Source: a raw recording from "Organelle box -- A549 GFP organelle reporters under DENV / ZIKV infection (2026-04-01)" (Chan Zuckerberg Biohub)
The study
Live A549 human lung adenocarcinoma cells, each well carrying one GFP-tagged organelle marker (SEC61B, TOMM20, EEA1 or CLTA), were imaged in 3D every 6 h on a spinning-disk confocal. Wells were uninfected or given Dengue or Zika virus, two wells per condition for this marker.

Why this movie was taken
It is one of 17 Zika fields with the EEA1 marker (well C5), part of a collection for comparing organelles and cell shape across conditions; it was not chosen for what it shows. Left: GFP-EEA1, marking early endosomes, as a maximum projection that may not span the full cell depth (gamma 0.7; brightest parts can saturate). Right: label-free phase, one plane, reconstructed from brightfield. Scale 0.352 µm per pixel. There are only 4 frames, at 0, 6, 12 and 18 h after the first frame. Filming began a few hours after virus was added; the exact delay and dose are not given. No channel reports which cells are infected. Cells can move, divide or detach unseen between frames. Bleaching, drift and focus are uncorrected. Fields of one well may overlap and are not independent replicates.

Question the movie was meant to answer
In a well given Zika virus, do the amount, brightness or distribution of EEA1 spots, or the cells' shape and number, change over 18 h or stay the same?

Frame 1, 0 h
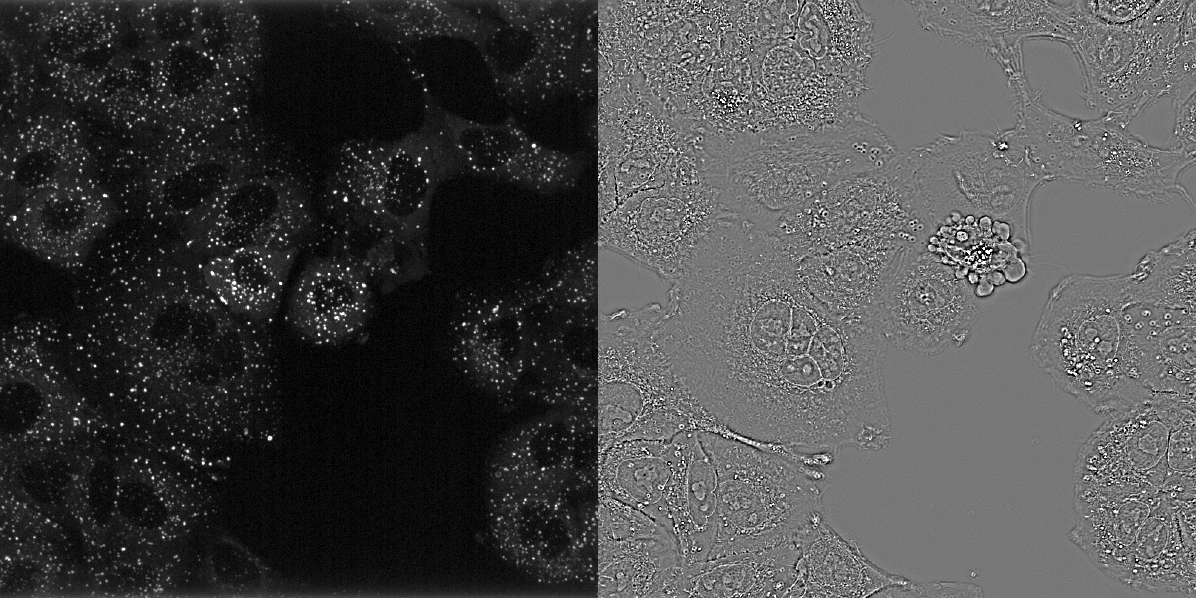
These A549 lung epithelial cells carry GFP-EEA1, a tether that Rab5 and the lipid PI3P recruit to early endosomes, where it helps incoming vesicles fuse before cargo is recycled or sent on for degradation. In other work, Zika virus enters through clathrin-coated vesicles, fuses from acidifying endosomes and then replicates on ER membranes. Since virus was added hours ago, much of the first round of entry has probably passed, so the movie mainly tests whether later infection disturbs endosomes or kills cells.

For now, most cells look well spread and attached, in islands separated by bare substrate. Their early endosomes are discrete puncta scattered through the cytoplasm, over a faint haze of probably unbound cytosolic EEA1 that leaves nuclei dark. Cells already differ: two compact neighbours near the centre hold brighter, larger-looking endosomes crowded around the nucleus, whereas a very broad cell beside them, apparently with several nuclei or a lobed one, has sparse, dispersed spots. Rounder, thicker cells would also stack more endosomes into the projection, so this is not necessarily endosome enlargement.

One cell is covered in blebs, consistent with apoptosis, and shows little EEA1 signal. Virus could be responsible, but so could ordinary culture death; infection is unmarked.

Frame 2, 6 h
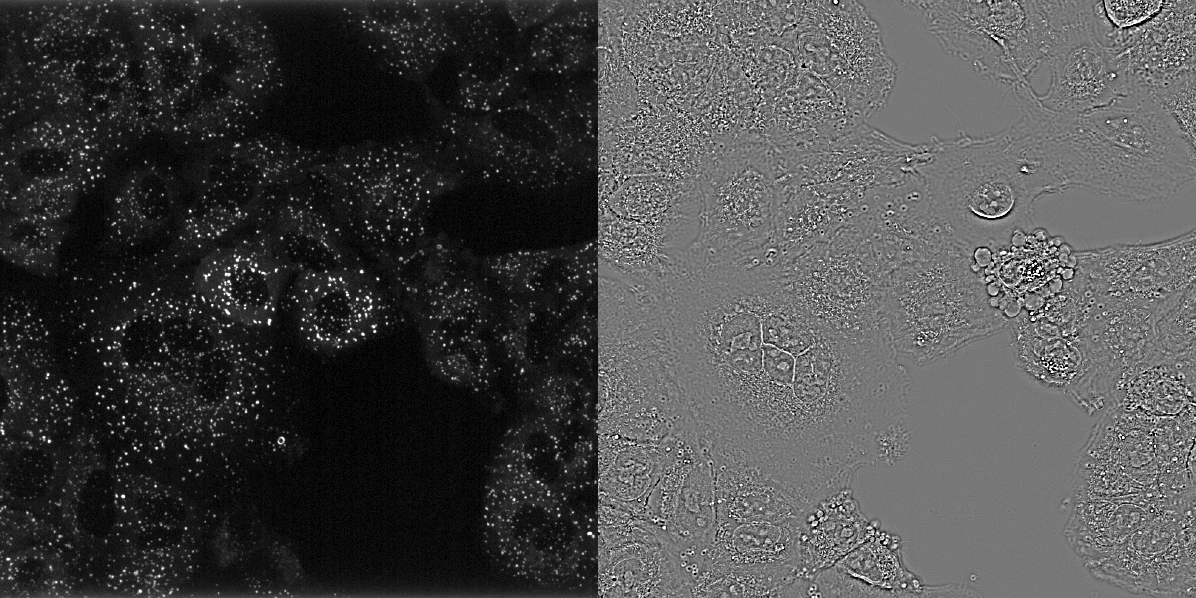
Over these six hours the cells mainly crawl and respread, while most early endosomes keep their scattered, punctate pattern. Cells of the neighbouring island have extended across bare substrate and now meet the central group, so the sheet is still motile.

The two EEA1-rich cells remain distinctive, with bright endosomes still ringing their nuclei. One has flattened and become more angular without losing them, which weakens my suggestion that cell thickness explains their brightness. A lasting difference in GFP-EEA1 level or endosome fusion is more likely, though neither can be tied to infection. The very broad cell shows several nuclei pressed together along sharp borders, favouring multinucleation, and it was already like this at the start. Its endosomes have brightened close to those nuclei, the beginning of a collar. At its ruffled margin an EEA1 ring about 2 µm across has appeared, perhaps a macropinosome, since these vesicles recruit EEA1 through PI3P (PMC4179697).

A blebbed cell persists, and a similar granule cluster beside its nucleus suggests it is the same one. Near the lower edge, a smooth EEA1-poor cell has been replaced by two adjoining EEA1-poor cells with blebs. They are possibly daughters respreading after division, though stress or arrival of a neighbour would also fit. A smooth, domed body about 15 µm wide, with clumps resembling nucleoli, overlies a spread cell beside the blebbed one. It may be that cell's raised nucleus or a small cell on top; the clumps argue against mitosis.

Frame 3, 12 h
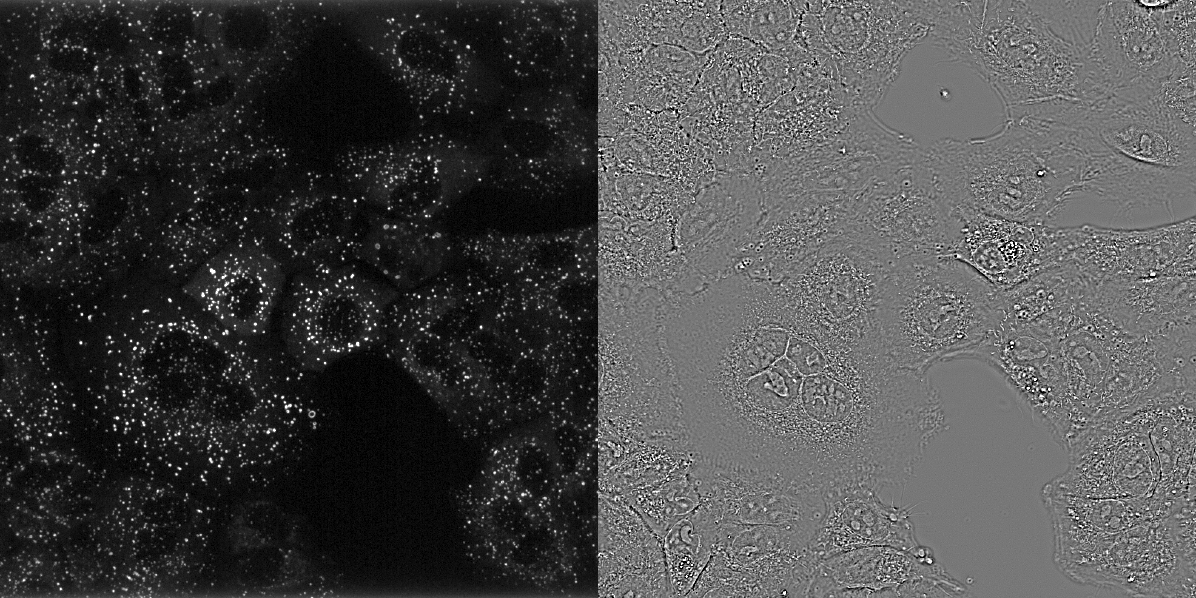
The cells have largely recovered their spread shape rather than dying. The heavily blebbed cell has probably become the compact, granular cell now wedged into the sheet, because a similar granule cluster lies beside its nucleus. The pair at the lower edge has flattened, keeping only a few blebs. Apoptosis of the blebbed cell therefore looks less likely, and reversible cortical stress fits better; the lower pair still fits respreading after division. The domed body is gone, and the spread cell there shows an ordinary flat nucleus, so I still cannot say whether a nucleus settled or a small cell left. Spreading neighbours have enclosed the upper gap.

In the multinucleated cell the endosomes have built a clear collar. Since 0 h, bright spots have about doubled within 12 µm of the nuclei, without thinning out farther away, so the cell is adding or brightening perinuclear endosomes rather than simply drawing in the peripheral ones. A thicker cell centre could contribute.

The compact cell still has weak EEA1 signal, but some is now in faint rings, suggesting swollen endosomes with EEA1 on their outer membrane. A brighter ring, about 2 µm across, again sits at the multinucleated cell's ruffled margin, perhaps a macropinosome.

The two EEA1-rich cells have flattened further and keep perinuclear endosomes over a stronger cytosolic haze than their neighbours, favouring higher GFP-EEA1 expression. Elsewhere endosomes remain scattered, with no field-wide collapse attributable to Zika.

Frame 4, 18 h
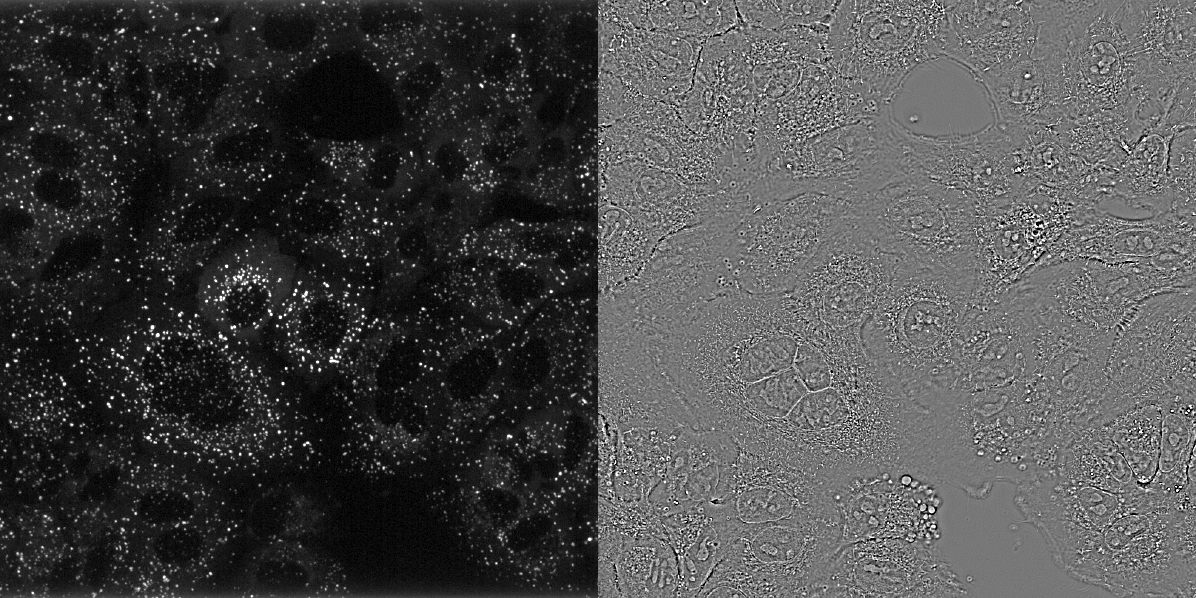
The sheet is still closing its gaps: cells from the right-hand island have advanced to the multinucleated cell, sealing much of the bare ground between them, and the right-hand gap is nearly shut. Bare substrate has fallen from roughly a quarter of the field at 0 h to about 4%. Such spreading argues against field-wide Zika killing by now, but cannot show who is infected; in other work wild-type A549 cultures kept their confluency for six days after low-dose Zika (PMC7349056).

The multinucleated cell's endosome collar, already clear at 12 h, is slightly denser and brighter around the nuclei, while endosomes farther out remain about as numerous as at 0 h. The cell has therefore gained bright perinuclear endosomes rather than emptied its periphery. Greater EEA1 recruitment, endosome fusion, dynein-driven gathering of new endosomes or a thicker cell centre could each contribute; a viral effect is only one guess. The marginal ring is gone, as are the rings in the granular cell, so those swollen vesicles were probably transient.

Both EEA1-rich cells keep bright perinuclear endosomes, though only one still has strong cytosolic haze. The granular cell remains spread, which further supports survival of the formerly blebbed cell. At the lower edge, one cell of the pair again blebs heavily along its free margin, yet it stays attached with a visible nucleus and nucleoli. Renewed cortical stress is more likely than committed death, but early death is not excluded. Elsewhere endosomes remain scattered.

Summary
EEA1 is recruited to early endosomes by Rab5 and PI3P and helps them fuse, so its puncta show where newly internalised cargo is sorted. In other work, Zika passes EEA1-positive endosomes within minutes and fuses from late endosomes (PMC6500006, Vero cells), then replicates on ER membranes.

From 0 to 18 h, most of these A549 cells kept scattered cytoplasmic endosomes while they crawled and spread. Separate islands met from 6 h, and bare substrate fell from about 23% to 4% of the field. Two neighbouring cells kept bright perinuclear endosomes throughout. In a large multinucleated cell, a collar of endosomes around the nuclei began by 6 h, was clear by 12 h and was slightly stronger at 18 h.

A heavily blebbed cell at 0 and 6 h probably became a compact, granular cell at 12 and 18 h; a similar granule cluster beside the nucleus supports this up to 12 h, but gaps of 6 h leave doubt. At the lower edge one smooth cell became a blebbed pair by 6 h, possibly by division. The pair flattened by 12 h, and one member blebbed heavily again at 18 h.

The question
The movie answers this partly. Spot density in covered areas rose only slightly, from about 63 to 70 per 1000 µm², and typical spot contrast barely changed. Three uninfected fields, from two wells, showed similar or larger rises (to 66–79), so nothing here separates Zika from culture growth; bleaching, focus and cell thickness could still hide modest effects. Spots show no field-wide collapse or redistribution; the clear change is the collar in one cell. Cells spread and changed neighbours, and blebbing stayed local, with no widespread loss. Uninfected fields also closed their gaps and contained some blebbed cells. Cell number is uncertain because cells entered the field and may have divided. Since infection is unmarked and filming began after virus addition, neither change nor stability can be assigned to Zika. An infection stain and more fields per well are needed.

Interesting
The multinucleated cell keeps its nuclei pressed together while bright endosomes build up around them: they roughly doubled within 12 µm of the nuclei, but those 12–18 µm away did not decline. This argues against simple inward movement of existing endosomes and suggests added or brighter ones, perhaps gathered by dynein at a shared microtubule-organising region, or a thicker cell centre. The build-up is fairly secure, the mechanism a guess. Co-imaging microtubules and centrosomes, full-depth stacks, dynein inhibition and viral-antigen staining would test it; membrane and nuclear labels would confirm a shared cytoplasm.

At that cell's ruffled margin, an EEA1 ring about 2 µm across appears at 6 and 12 h and is gone by 18 h. It could be a macropinosome or swollen endosome; I am moderately sure it is a vesicle, but not that it is the same one. Similar rings occur in uninfected wells, so it need not involve virus. Fluorescent dextran uptake and imaging every minute would help.

The blebbed cell appears to survive as a compact cell, with faint EEA1 rings at 12 h. Blebbing may therefore be reversible cortical stress rather than committed apoptosis. My confidence is moderate because the cell was not followed continuously. Imaging every few minutes with caspase and membrane-integrity reporters would distinguish recovery from replacement.

